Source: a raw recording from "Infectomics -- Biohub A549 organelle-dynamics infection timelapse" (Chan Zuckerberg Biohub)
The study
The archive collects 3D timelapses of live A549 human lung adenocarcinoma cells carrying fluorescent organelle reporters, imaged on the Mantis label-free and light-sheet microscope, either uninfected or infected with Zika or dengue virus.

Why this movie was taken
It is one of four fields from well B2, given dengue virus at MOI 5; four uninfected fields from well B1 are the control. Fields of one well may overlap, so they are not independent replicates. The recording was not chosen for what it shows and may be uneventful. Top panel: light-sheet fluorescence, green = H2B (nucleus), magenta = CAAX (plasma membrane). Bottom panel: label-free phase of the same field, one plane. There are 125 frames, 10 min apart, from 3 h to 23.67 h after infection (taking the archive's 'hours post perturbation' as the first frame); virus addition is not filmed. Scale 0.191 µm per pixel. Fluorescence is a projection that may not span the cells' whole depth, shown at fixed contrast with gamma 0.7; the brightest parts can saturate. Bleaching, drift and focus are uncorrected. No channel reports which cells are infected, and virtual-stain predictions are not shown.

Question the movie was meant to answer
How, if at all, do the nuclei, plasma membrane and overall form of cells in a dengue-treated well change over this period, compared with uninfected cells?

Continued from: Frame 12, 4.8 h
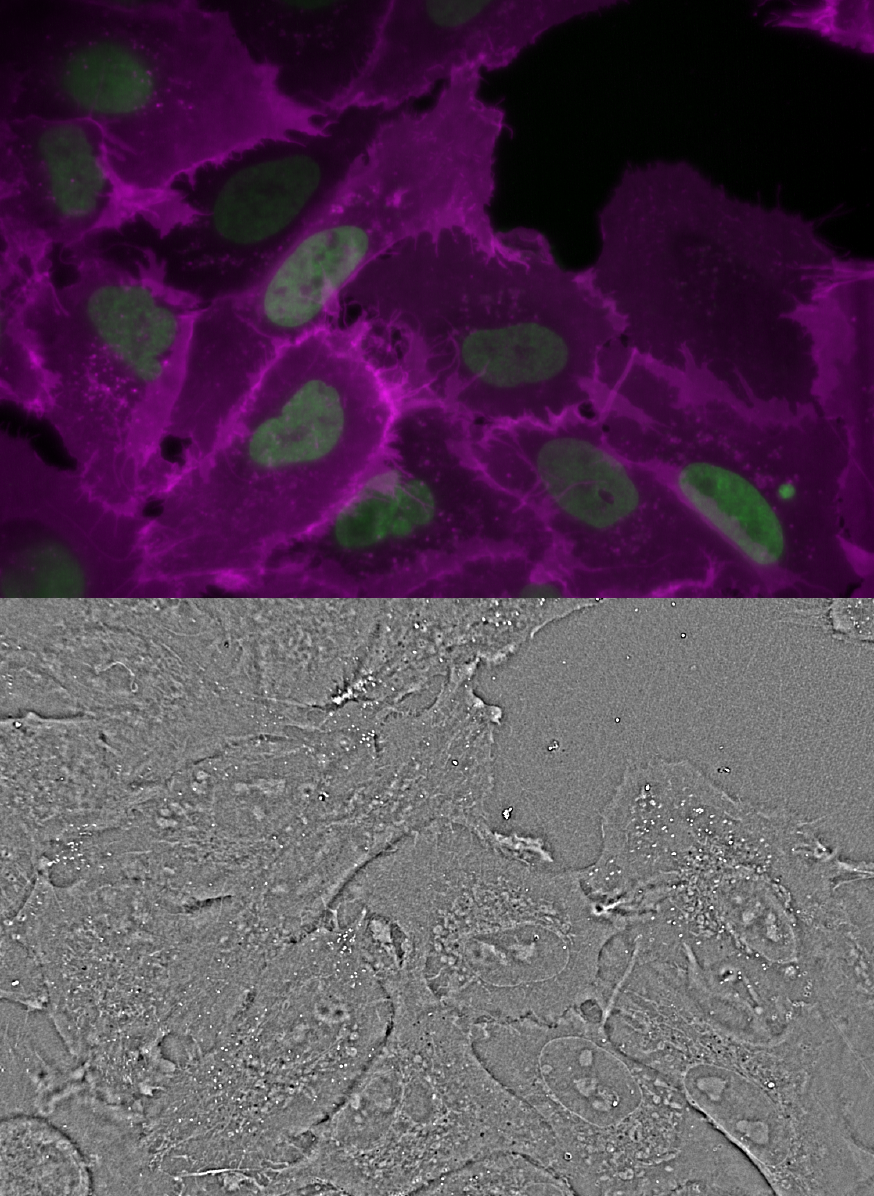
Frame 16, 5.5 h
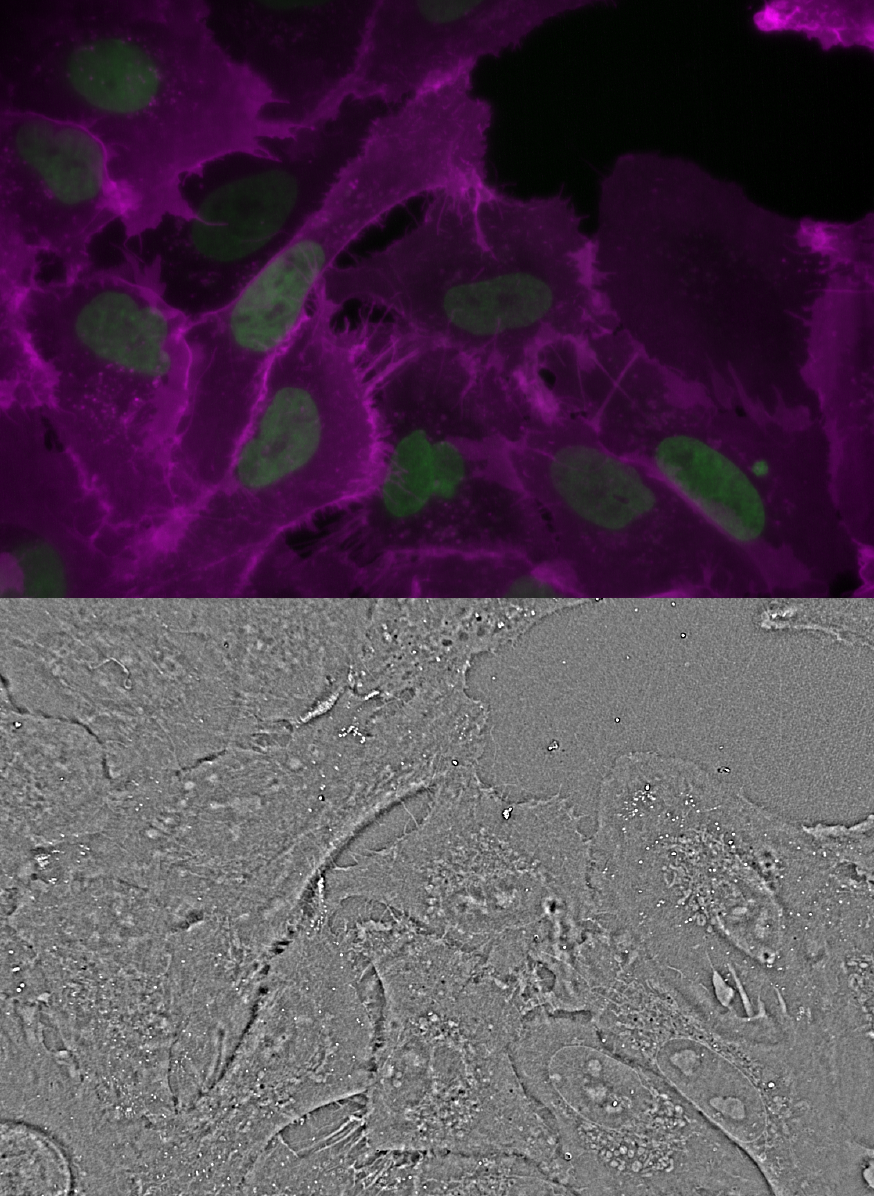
The central cells are separating. The one with the dim nucleus, beside the open substrate, now behaves as a polarized migrating cell. At 5.0 h it throws a curled ruffle into the notch next to the H2B-negative cell, and by 5.2 h this has settled into a flatter, advanced lamella. Its opposite margin loosens around holes, then becomes fibres and crumpled membrane at 5.2–5.3 h. Its nucleus shifts about 10 µm toward the front, so Rac-driven protrusion and myosin-driven rear release are probably coupled.

As it pulls away from the upper bright cell, a fibre-spanned slit opens at 5.0 h and lengthens. The indented-nucleus cell also withdraws, leaving comb-like fibres across new gaps. Its margin slides off the neighbouring lobed nucleus, supporting overlap. That nucleus was already lobed at 4.8 h, so its clearer shape is partly uncovering.

The lower sister's pores toward its large neighbour have largely closed, but holes reopen between the sisters. Nothing points specifically to dengue.

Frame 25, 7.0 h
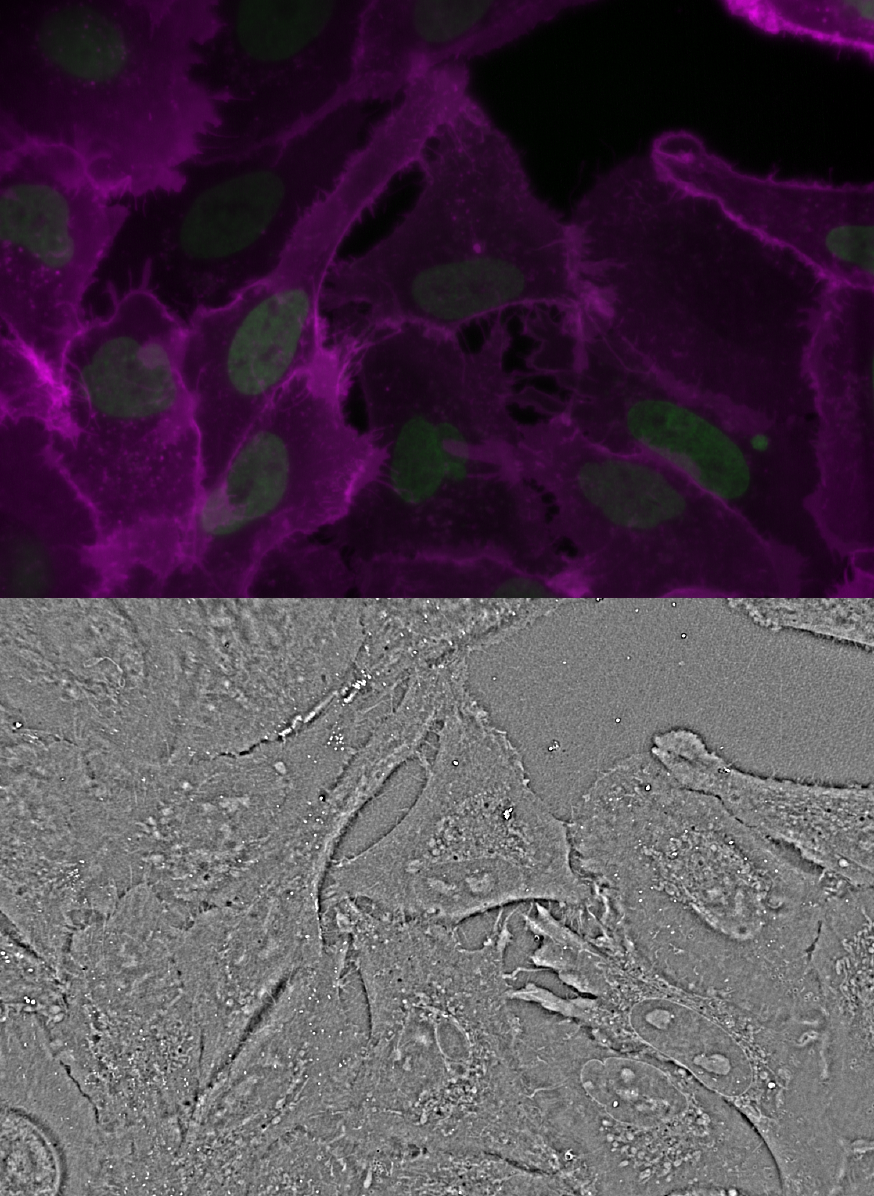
The central sheet is parting under tension while individual cells keep migrating. The dim-nucleus cell beside the open substrate becomes triangular. Its nucleus moves about 7 µm, now more sideways, toward the upper bright cell, than forward, and its rear tightens into a smooth, concave edge from 6.3 h, probably a contractile actomyosin arc between anchored corners. Behind it, holes open and widen, bridged by CAAX strands. The cells below answer with thick folded ruffles into the gap, clear in phase.

The nuclei of the sisters and the two bright-nucleus cells shift 9–13 µm away from the open substrate, so the group is moving apart, not drifting with the stage. From the right, a new cell extends a long process along and probably over the H2B-negative cell. Its tip curls into a ruffle by 7.0 h, with its nucleus following.

A CAAX-rich patch persists over the indented nucleus's lower pole from 6.3 h; overlap or a perinuclear membrane fold could explain it. The probable micronucleus travels with its nucleus, supporting that reading. General H2B dimming is mainly bleaching, since uninfected cells fade alike. None of this specifically indicates dengue.

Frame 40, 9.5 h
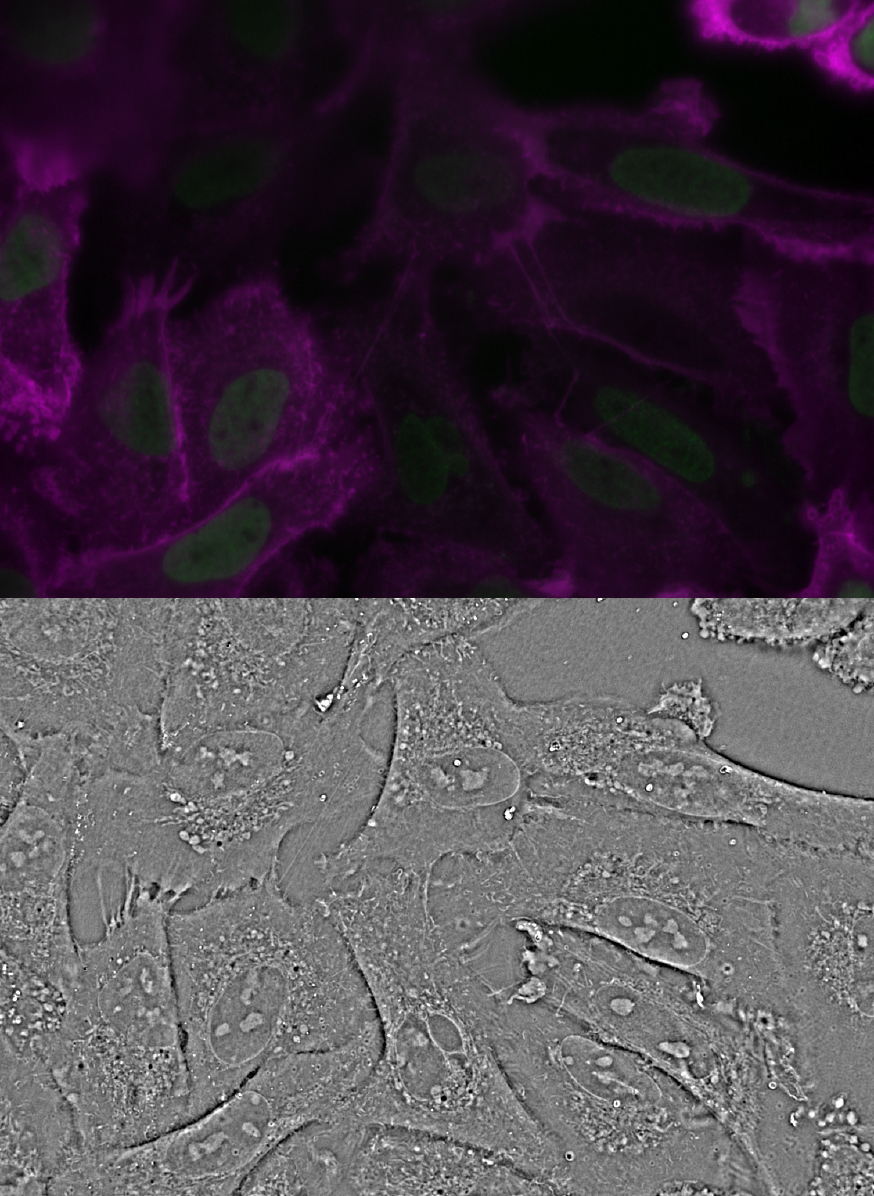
The upper bright cell gives up its long tail and becomes compact. The tail thins into a thick, phase-bright cord by 7.8 h, frays into fibres at 8.3–8.7 h, and by 9.0 h only a few CAAX strands remain. Actomyosin shortening with release of rear adhesions is the likely cause. Its opposite flank spreads as a fringed lamella, and a straight, CAAX-dense border lies against its left neighbour, which is the lower sister of the early division, suggesting overlap or firm apposition.

The newcomer behaves as a migrating cell: its tip meets the dim-nucleus cell at about 8.3 h, and its nucleus follows by at least 35 µm. The dim-nucleus cell's own nucleus advances about 20 µm toward open substrate, while its smooth rear arc breaks into fibres and small protrusions.

Across the open substrate, a cell rounds up by 8.3 h, its H2B drawn into a compact, intense mass; from 9.2 h two intensely CAAX-positive rounded cells, each with H2B, sit side by side. Division is likely, though the field edge hides its stages. The blurred, dim fluorescence at 9.5 h is probably defocus, since phase still shows intact nuclei. Nothing indicates dengue damage.

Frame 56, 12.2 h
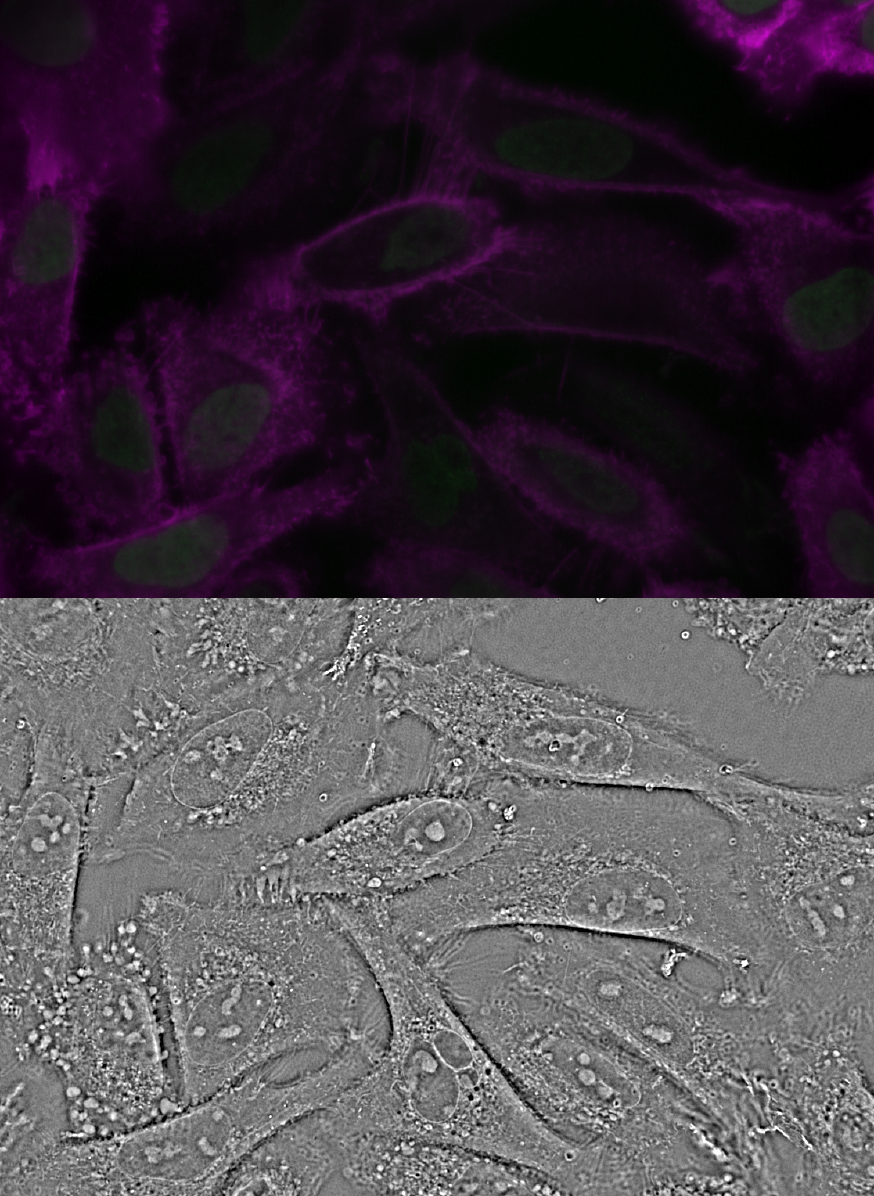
The dim-nucleus cell reverses, giving up its lamella at the open substrate as the newcomer moves in. It narrows to a triangle by 10.8–11.3 h, then to a lens-shaped cell with CAAX-dense margins by 11.7 h. Its nucleus moves about 13 µm back while the newcomer's advances about 23 µm, with CAAX fibres spanning the vacated area. Contact inhibition of locomotion is plausible: contact would dampen Rac at the old front and let myosin contract it. Simple loss of adhesion would look similar.

The straight border between the upper bright cell and the lower sister splits into two margins by 12.2 h, so it was a contact under tension. From 10.8 h the sister's edge fills with round beads in phase, probably blebs from cortical contraction. Early injury is possible, but its nucleus keeps distinct nucleoli. Uninfected cells bead at similar times, so beading is no marker of dengue.

The rounded pair extends transient lobes, then a flat lamella, consistent with post-mitotic spreading. One lower nucleus loses visible H2B yet persists in phase, so sheet depth is the likelier cause. No change here is specific to dengue.

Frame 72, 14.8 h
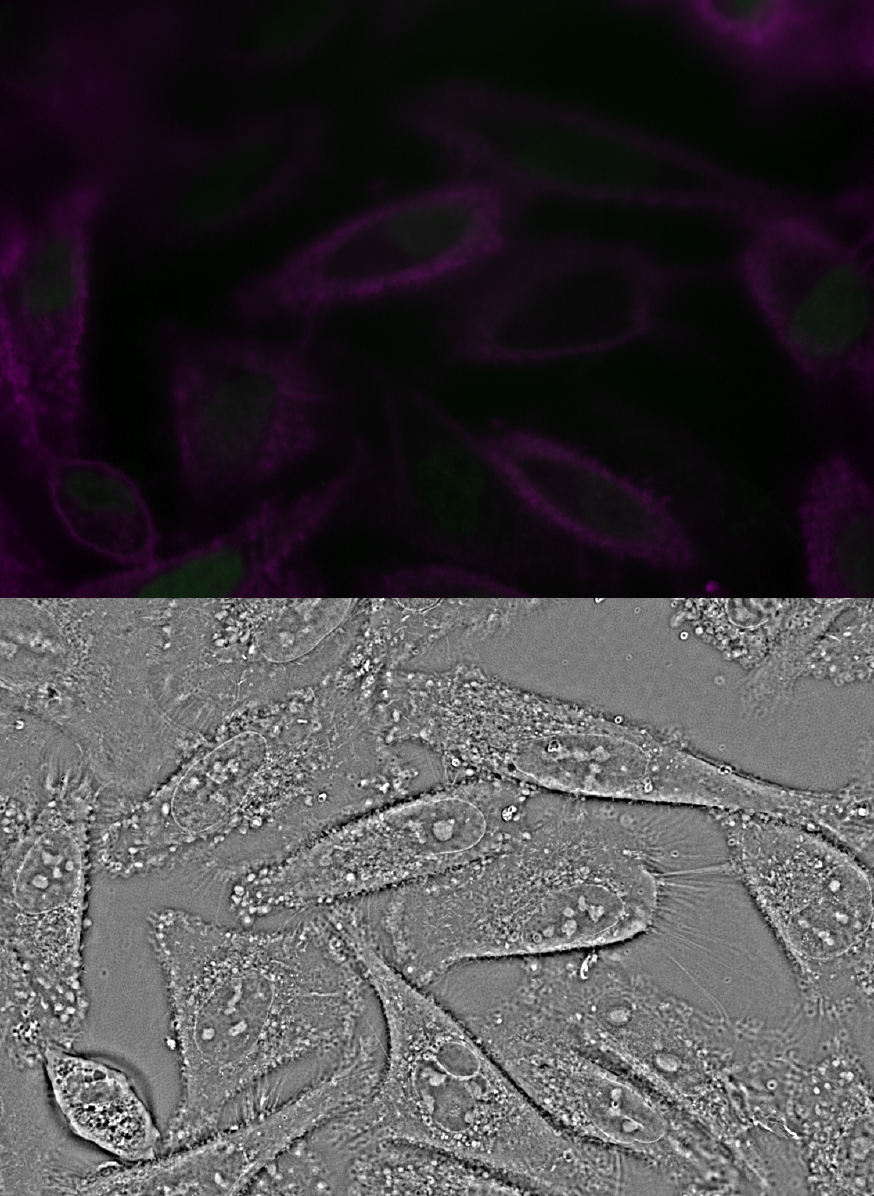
The beaded lower sister is collapsing into a compact body, which makes injury more plausible than it was at 12.2 h. It detaches along its border with the upper bright cell, forms finger-like projections at 12.7–13.0 h, and by 13.5 h is a dense, blebbing spindle. At 14.8 h its CAAX outline is smooth and continuous, but phase shows a coarsely granular interior without clear nucleoli. Strong actomyosin contraction with loss of adhesion probably drives this. Its H2B area falls from about 160 to 107 µm² and becomes patchy, but is neither fragmented nor chromosome-like, so this is neither classic apoptosis nor clear mitosis. Dengue-induced stress is possible but unproven.

The H2B-negative cell holds its broad lamella, creeping back only slightly until 14.7 h, then withdraws about 10 µm within a single ten-minute interval, leaving taut retraction fibres, so adhesions probably failed abruptly. The dim-nucleus cell stretches into a long spindle. Several other cells narrow with beaded margins, so the culture is less spread, a change uninfected cells share; blurred late fluorescence is probably defocus and cannot show marker loss.

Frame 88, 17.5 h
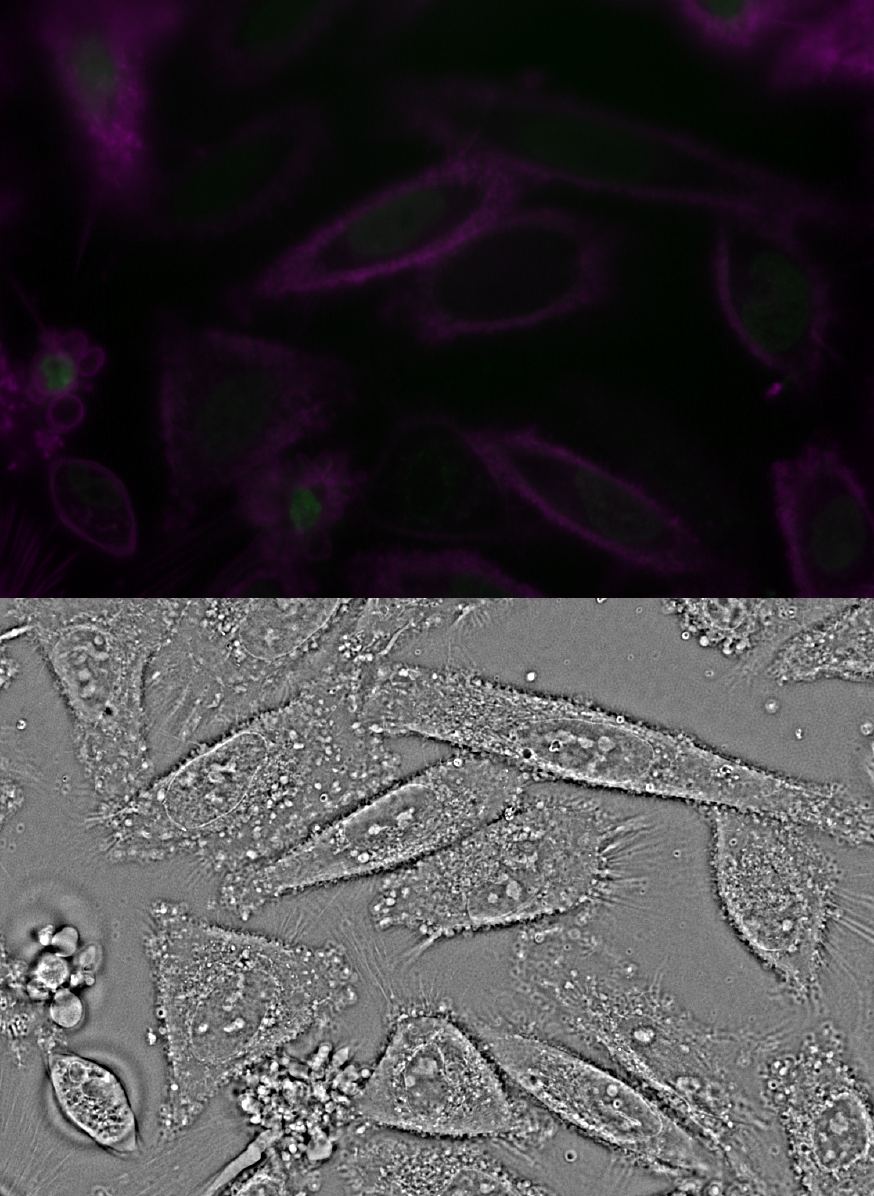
The culture is still dividing as its first apoptotic-looking deaths occur. A flat upper-left cell rounds up at 16.0–16.3 h on long retraction fibres, shows a compact, curved H2B mass and edge blebs at 16.5 h beside a second rounded body, then respreads; by 17.5 h it is flat with nucleoli again. That is mitotic exit, although the field edge hides the other daughter.

The two cells flanking the compact lower sister collapse as clusters of blebs. The upper sister goes at 17.3 h and the indented-nucleus cell at 17.5 h. At 17.0–17.2 h both still have large, even nuclei; by 17.5 h each H2B area has shrunk from about 120 and 165 µm² to 30–35 µm² and grown brighter. In the indented cell H2B is already condensed at 17.3 h, before its body collapses. CAAX outlines several blebs as membrane-bound spheres. Caspase activation probably drives this: in other apoptotic cells, cleaved ROCK1 hyperactivates myosin while chromatin condenses.

The compact lower sister remains smooth-edged, coarsely vacuolated and dim in H2B, which favours non-apoptotic injury. The lower-central cell loses its long process at 17.5 h; the adjacent collapse may have disturbed its anchorage. Light stress or background death could explain these losses as well as dengue, and infection is unmarked.

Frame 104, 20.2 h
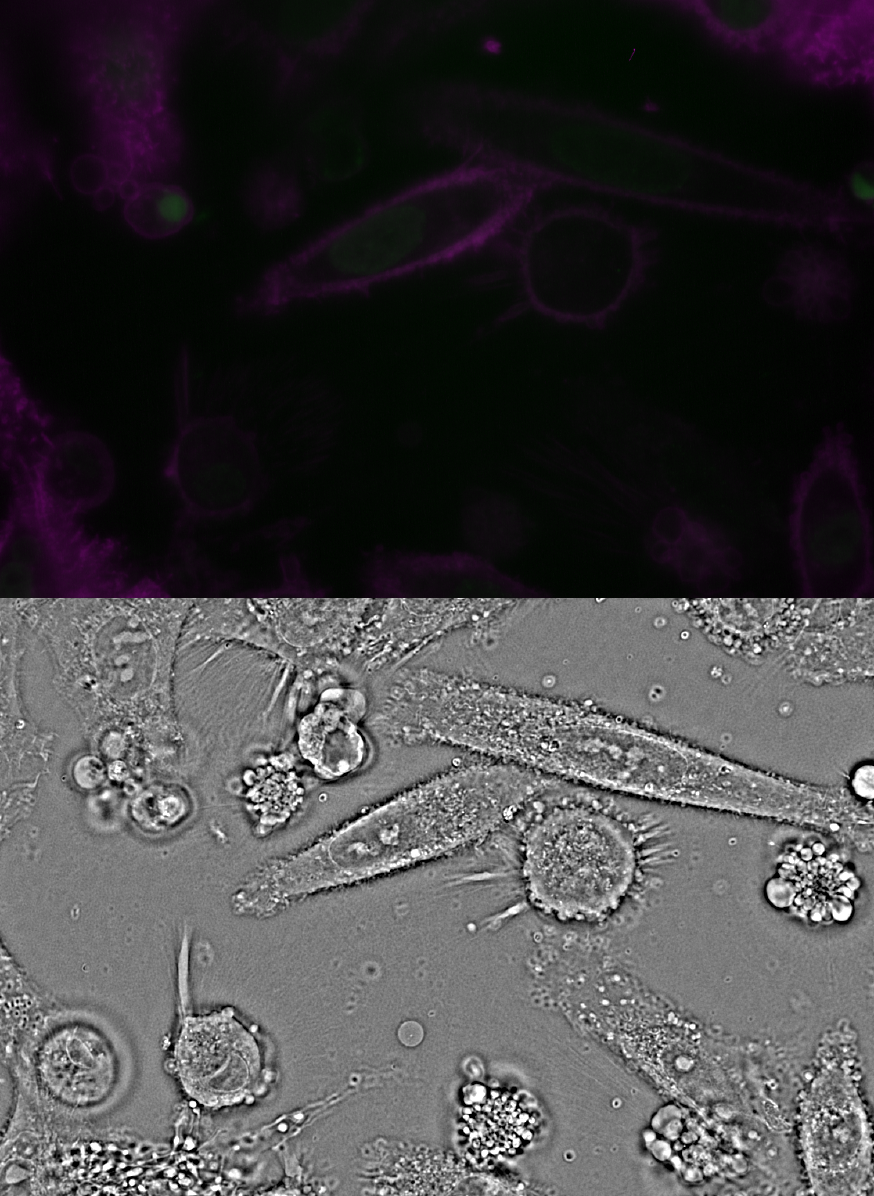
Death is now spreading through the culture. Four more cells collapse abruptly: the one at the right at 18.5 h, the lower-central cell at 18.7 h, a large flat upper-left cell at 19.8 h and the lower spindle by 20.2 h. Each passes from attached to grape-like blebs within ten to twenty minutes, so caspase-driven myosin contraction is probable. The flat cell leaves two blebbed masses, perhaps fragments. Chromatin condensation is not clear in these four, probably because they lift out of the sheet, but the upper sister's corpse shows it: its H2B splits into pieces at 17.7 h and later forms a compact ball inside a CAAX-bounded sphere, as in apoptotic nuclear fragmentation. The upper bright cell, flat with nucleoli at 20.0 h, has rounded up on a long retraction fibre by 20.2 h.

The lower-central cell's earlier change to a triangle now looks more like a prelude to death than lost support from its neighbour.

The H2B-negative cell rounds gradually from 18.3 h, anchored by retraction fibres, and its nucleoli disappear from phase; mitosis or early death could explain this. The compact lower sister rounds up, still smooth-edged. The central and upper spindles persist with intact nuclei. Uninfected cells filmed in parallel also round up, bleb and shrink over these hours, so this loss cannot be credited to dengue from form alone.

